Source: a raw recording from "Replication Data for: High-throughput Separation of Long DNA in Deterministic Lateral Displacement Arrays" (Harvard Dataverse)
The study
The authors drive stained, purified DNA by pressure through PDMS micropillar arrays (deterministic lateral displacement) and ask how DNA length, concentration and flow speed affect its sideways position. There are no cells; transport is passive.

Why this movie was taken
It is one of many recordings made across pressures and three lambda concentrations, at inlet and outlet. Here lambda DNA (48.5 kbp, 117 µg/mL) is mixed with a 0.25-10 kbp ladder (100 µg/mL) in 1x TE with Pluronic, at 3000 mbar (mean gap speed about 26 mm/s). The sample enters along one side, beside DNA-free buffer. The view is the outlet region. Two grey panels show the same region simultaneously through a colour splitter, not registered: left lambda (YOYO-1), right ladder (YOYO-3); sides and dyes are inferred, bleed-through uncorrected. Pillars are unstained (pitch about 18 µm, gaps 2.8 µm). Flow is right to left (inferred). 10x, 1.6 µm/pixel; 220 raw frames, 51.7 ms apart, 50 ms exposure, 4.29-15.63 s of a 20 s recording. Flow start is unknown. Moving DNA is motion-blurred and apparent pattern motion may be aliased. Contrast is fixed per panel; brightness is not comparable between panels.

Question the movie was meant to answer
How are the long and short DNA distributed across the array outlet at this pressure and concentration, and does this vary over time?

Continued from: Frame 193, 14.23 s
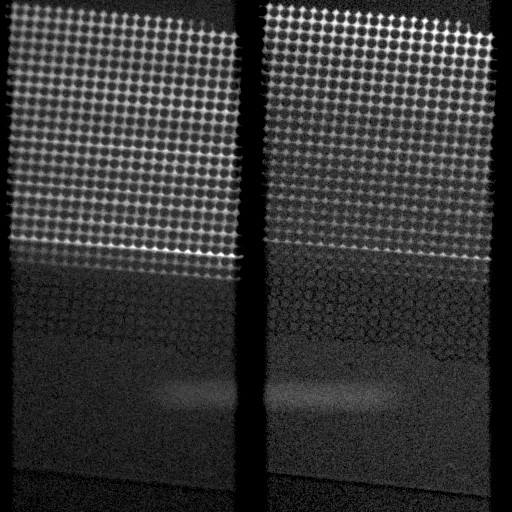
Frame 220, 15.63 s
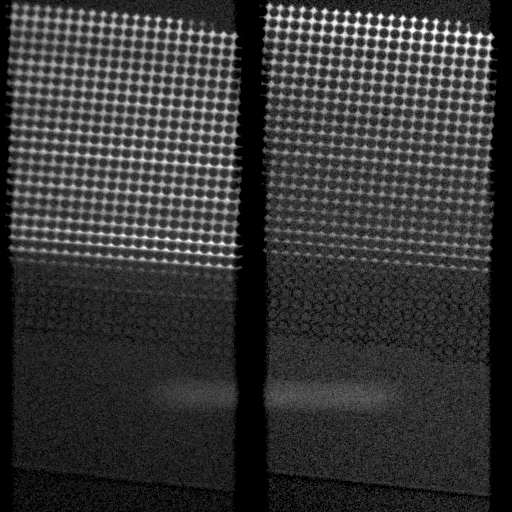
Lambda keeps trading the lead among the same outer paths and ends the recording with no lasting drift. By 14.44 s it bunches into the two rows inside the favoured one, with a DNA-poor band behind them, as at 9.99 s. Here the band was already present an exposure earlier, before the lanes strengthened, so local sideways gathering need not explain it. By 14.80 s the favoured row leads and the rows beyond have nearly emptied. By 14.96 s they have refilled and the edge has stepped out again to the lane two rows beyond, which then weakens. Lambda also fills the second inner row by 15.37 s.

At 14.59 s a bright, thin streak enters the empty buffer about five rows past the edge, and at 14.65 s it continues from near where it stopped to the downstream side. This confirms the inferred flow direction. Like the streak at 6.88 s, it has no clear counterpart in the ladder panel, so it was not ordinary lane DNA and may be a clump or a contaminant.

At 15.63 s the usually depleted row forms a sharp edge beside the favoured row and its inner neighbour, while a faint lane marks the far path. Lambda's outlet thus fluctuates around recurring paths, probably through collective viscoelastic motion upstream, though unsteady flow is not excluded.

The ladder's gradient holds throughout; its faint lanes still follow lambda's, leaving bleed-through or shared transport unresolved.

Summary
Pressure drives stained DNA through a pillar array. Small coils mostly follow the streamlines, while effectively large ones are bumped sideways, row by row. Lambda, soft and probably near overlap at 117 µg/mL, should be strongly stretched here. Throughout the movie it fills about three-quarters of the pillar rows, ends at a steep edge and carries narrow lanes. The ladder is densest near the upper wall and thins across the array.

Lambda never settles. Its edge steps out about two rows by 4.50 s and back by 4.76 s. One outer row, already the edge lane at 4.29 s, repeatedly regains the lead (7.19–7.60, 9.26, 11.54 and 14.23 s) and leads its neighbours in nearly half of all exposures. The two rows inside it take over at other times (8.07 and 9.62 s), and a far path fills briefly at 9.26–9.31, 12.32–12.37, 12.63–12.94, 13.46–13.51 and, faintly, 15.63 s. Lane patterns persist only about one or two exposures, and no lasting drift follows. Collective viscoelastic motion upstream is the likeliest cause: DNA waves in pillar arrays are known to disturb this kind of sorting (PMC10893274). In a companion recording with 3.7 µg/mL lambda at the same listed pressure, row signals vary by at most about 15% at the stream's edge, against roughly 20–40% here. Unsteady pressure alone is therefore unlikely, though not excluded.

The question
The movie answers this partly. Lambda reaches from the upper wall across about three-quarters of the rows with a steep outer edge, while the ladder declines gradually (4.29 s, and every later frame). In the outer rows the ladder panel follows lambda at a nearly fixed share, about half. If that share is bleed-through, the ladder's own signal halves within about five rows of the wall and is gone by about fifteen, leaving the outer rows almost pure lambda. Lambda is therefore probably displaced further on average, but it still fills the ladder's rows too, so separation is incomplete.

Lambda's distribution clearly varies: lanes change rows within one or a few exposures, and the edge moves by one or two rows (out at 4.50 and 6.00 s; in at 4.76, 9.05, 11.80 and 14.80 s). The ladder's broad gradient looks steady. Uncorrected bleed-through, inferred panel identities and non-comparable brightness prevent a firm ladder result. One recording cannot establish the effect of pressure or concentration, and aliasing hides how fast lanes switch.

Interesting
1. Lambda reuses certain outer rows, and the far path can fill while the rows between hold only haze (12.89 s). The array may offer preferred paths that upstream streaks fill unevenly. Recurrence is well supported; the cause is not. Test: image inlet, middle and outlet together at higher frame rate, while logging pressure.

2. Lambda sometimes bunches into strong lanes beside DNA-poor bands (9.99 and 14.44 s), as if crowded coils gathered one another sideways. Confidence is low: over the whole movie neighbouring rows vary almost independently rather than trading DNA, and the 14.44 s band preceded its lanes. Uneven supply from upstream fits better. Test: dilute lambda in steps at the same pressure, vary pressure, and compare beads in a Newtonian fluid of matched viscosity.

3. The ladder's faint lanes copy lambda's at a nearly fixed share, which favours bleed-through. Yet two bright streaks in the buffer (6.88 and 14.59–14.65 s) leave almost no trace in the ladder panel. Either they are not ordinarily stained lambda, or the lanes contain ladder dye, through exchange or carried ladder DNA. Test: run lambda alone and ladder alone in both channels, swap dyes, and size collected outlet fractions on a gel.

